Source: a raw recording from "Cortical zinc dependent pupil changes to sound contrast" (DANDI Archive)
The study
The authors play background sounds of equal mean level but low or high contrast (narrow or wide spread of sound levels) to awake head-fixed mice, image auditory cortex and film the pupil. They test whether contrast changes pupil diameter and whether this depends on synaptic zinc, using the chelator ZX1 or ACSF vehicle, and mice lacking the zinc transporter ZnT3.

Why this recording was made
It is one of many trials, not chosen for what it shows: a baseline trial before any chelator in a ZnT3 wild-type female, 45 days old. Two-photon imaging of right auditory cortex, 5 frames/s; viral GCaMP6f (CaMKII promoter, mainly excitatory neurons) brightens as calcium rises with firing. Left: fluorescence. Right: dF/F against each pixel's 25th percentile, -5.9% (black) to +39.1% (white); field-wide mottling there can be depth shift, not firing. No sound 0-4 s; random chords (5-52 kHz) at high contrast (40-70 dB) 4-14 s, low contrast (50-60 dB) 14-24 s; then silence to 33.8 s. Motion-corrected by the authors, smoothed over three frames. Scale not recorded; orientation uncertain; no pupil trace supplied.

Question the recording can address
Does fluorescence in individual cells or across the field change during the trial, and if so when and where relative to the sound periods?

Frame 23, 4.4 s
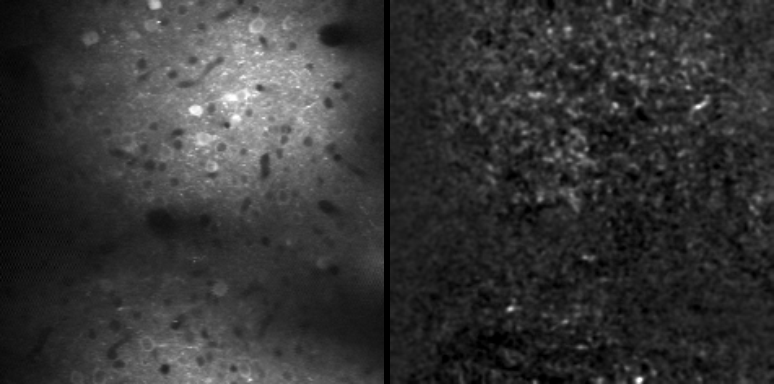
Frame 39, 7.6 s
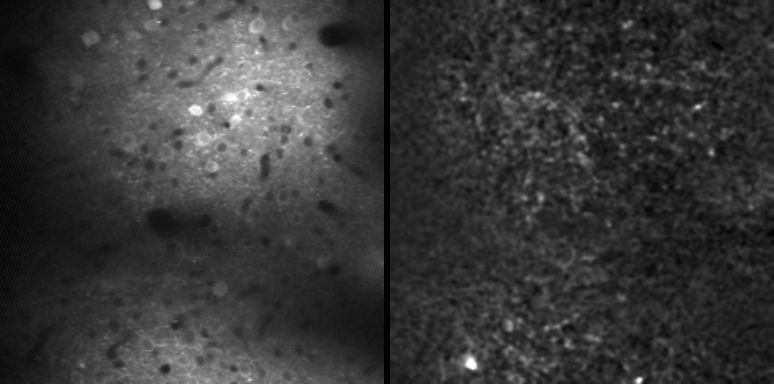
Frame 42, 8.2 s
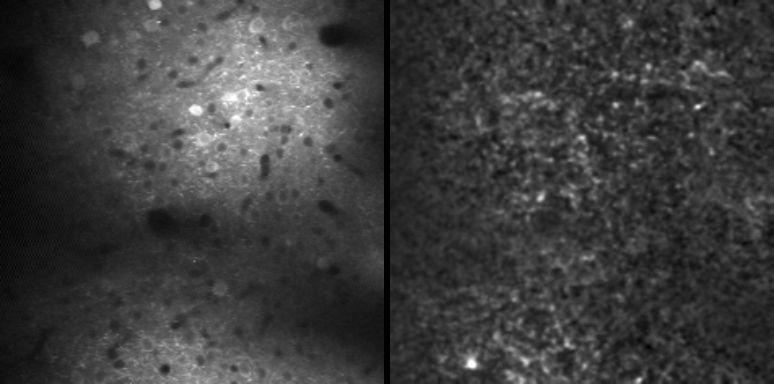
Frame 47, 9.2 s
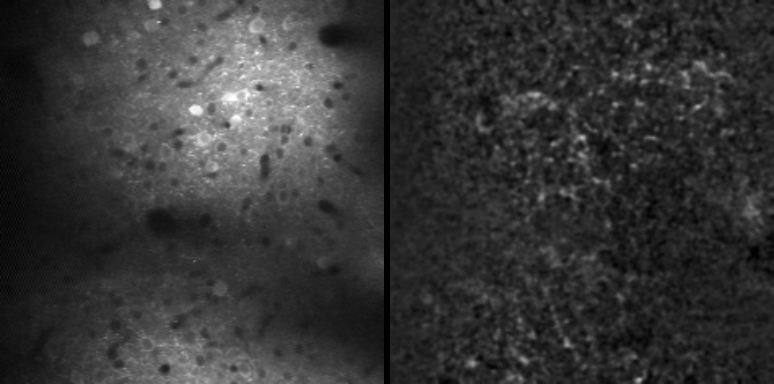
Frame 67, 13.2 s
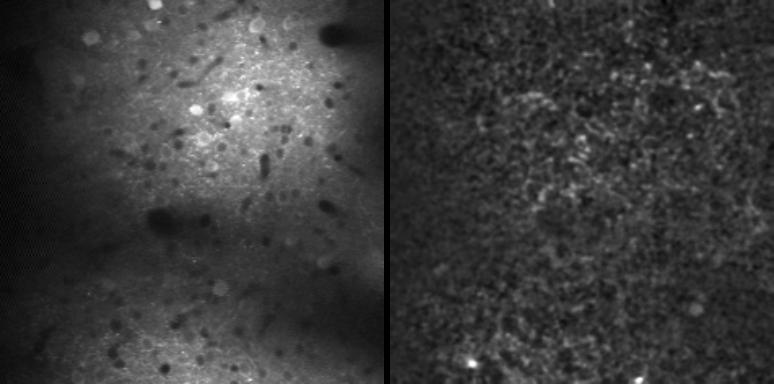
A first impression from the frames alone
One small structure is raised only while sound plays. It is at baseline at 3.6 s, nearly 20% up by 4.2 s, fluctuates through both contrasts to about 40% at 21.8 s, and is gone by 24.8 s. Its swings do not closely follow the field-wide mottling, which favours sound-driven calcium in a dendrite or grazed soma. However, onset and loss both coincide with focus changes. Its average is higher in low than in high contrast, which could reflect contrast gain, time in the trial or slow drift.

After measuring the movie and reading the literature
One tiny cortical structure glows throughout the sound
In one trial from one mouse's hearing cortex, one spot a few pixels wide, beside a nerve cell, was brighter in all 100 frames around the 20-second sound than in any of 61 silent frames, most likely because that piece of a neuron was active and not because the brain moved, although movement at the start of the sound could not be fully excluded.

The test that matters most came out one-sided: movement in depth is well excluded at the end of the sound, but not at its start. Repeat trials, true depth, chord sequence, pupil and movement could not be tested at all.

Excitatory neurons in auditory cortex can keep firing while a sound lasts. In this trial one small piece of a neuron appears to do so. The spot sits at the lower edge of the field beside a ring-shaped cell and is about three raw pixels wide. It was brighter in 100 of 100 frames around the sound than in any of 61 silent frames, and was the only one of 24 active spots to be so. It rises at about 4.0 s, reaches about 30% by 4.2 s, shows about ten separate transients, and decays with a time constant near 0.4 s when the sound stops. The change panel clips it; its true peak is 60-85%.

The brain shifts in depth when the sound starts, so focus is the main rival. After the sound, each of 10 silent frames (25.0-26.8 s) was paired with the sound frame it most resembled. The spot was higher in sound in 10 of 10, by 37-48% on average, and no other spot in the field differed by even 25%. These frames belong to one episode. Before the sound, matches are poor. By the whole-field match, the nearest sound frames are near 11 s, when the spot is at its trough, and the difference is only 8%; by local matches it is about 40%, with other spots differing too. Field components also explain over half of its variance within the sound. Focus may therefore shape its size. Against focus as the whole cause, raw brightness doubles while the neighbouring ring hardly changes, and position is fixed.

Seen: a compact brightness change locked to the sound. Inferred: calcium. Untested: whether the drive is auditory, or arousal and movement as reported for visual cortex, and whether the structure is dendrite or soma. Smoothing, clipping, averaging or excerpting could not have produced it, since the unsaturated fluorescence panel of this whole single-plane trial shows it too.

The higher mean in low contrast is not evidence of contrast gain: its first five seconds (37%) resemble high contrast, and the rise comes after 19 s.

Two of five other mice had spots active mainly during sound, neither raised throughout as strongly as this one. Sound-evoked dendritic calcium in auditory cortex is published (PMC5928246). The source paper was not readable. The finding is real, probably an ordinary sustained response, seen once.

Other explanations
Axial focus change bringing a static bright object into plane: about 12%. For: small objects are z-sensitive (PMC7318612, opened); onset coincides with a field shift; the focus state nearest to pre-sound (about 11 s) has the spot at its lowest; field components explain over half of its within-sound variance. Against: 10 of 10 well-matched post-sound frames lack it, raw brightness doubles while the adjacent ring barely changes, and it falls faster than the field. A mix of calcium and focus-dependent amplitude is likely.

Lateral motion or crop-edge artefact: about 2%. Mean shift is at most 0.03 px and the spot is about 12 raw px inside the raw edge; the authors' own correction was not inspected.

Display, smoothing, averaging or excerpting: about 1%. The clip is the whole trial, single plane, with no projection; the dF/F baseline and clipping cannot create it, because the fluorescence panel shows the same trace unsaturated. Three-frame smoothing blurs the edges by one frame only.

Real calcium driven by sound-evoked arousal or movement: about 13%. PMC9905016 (opened) shows such movement-related activity in visual cortex. No pupil or movement trace here, so untested.

Chance timing: about 3%. Selected by looking; both edges align within about one frame and 13 window shifts reach at most 6.0 against 21.4.

Contrast gain as cause of the later rise: cannot tell; one switch in one order, and slow adaptation, focus drift or particular chords fit as well.

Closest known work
Nearest: PMC5928246 (opened, passages): two-photon calcium imaging in auditory cortex of behaving mice, some dendrites with transients evoked by sound and signals resolved to single spines. Same: sound-linked calcium in a small process. Differs: synthetic dye in an identified cell; I saw no 20 s chord background. Left as new: only an example under a long chord background, not a new principle.

PMC6230796 (opened, passages): random chords in mouse auditory cortex; 159 of 160 multi-units had a smaller largest receptive-field coefficient in high contrast. Same stimulus family; electrophysiology, no subcellular imaging.

PMC5876454 (opened, passages): zinc and ZX1 in awake auditory cortex with GCaMP; tone responses in the passages seen.

PMC7459331 (opened, passages): prolonged burst firing to learned sounds in about 5% of layer 2/3 cells, largely absent in untrained mice. Differs: trained animals.

PMC13725235 (abstract only): onset, sustained and offset responses across the auditory system.

PMC7318612 (opened): z-motion changes brightness of small structures. PMC9905016 (opened): sound-evoked movements predict activity in visual cortex.

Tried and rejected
One-component focus regression: uninformative, cross-validated R2 -0.13 (local) and 0.08 (global). My first focus test (40 best pairs, -0.7% against 54.5%) used only 4 neighbouring silent frames (25.2-25.8 s), one episode; replaced by one pair per silent frame, which gives a smaller 37-48%. A single-window comparison (13.0-13.4 against 25.0-25.2 s) gave 49.5% for the spot, but a separate flashing structure at (364, 82) gave 51.9%, so it is not unique there. Pre-sound matching: weak, reported as such. Other sound-biased spots such as (137, 192) look like the field-wide pattern and were treated as mottling, not proven. Contrast preference: not upheld by half-periods. Link to the ring neuron: correlation 0.51 within sound, equal to the surround, so no link shown.

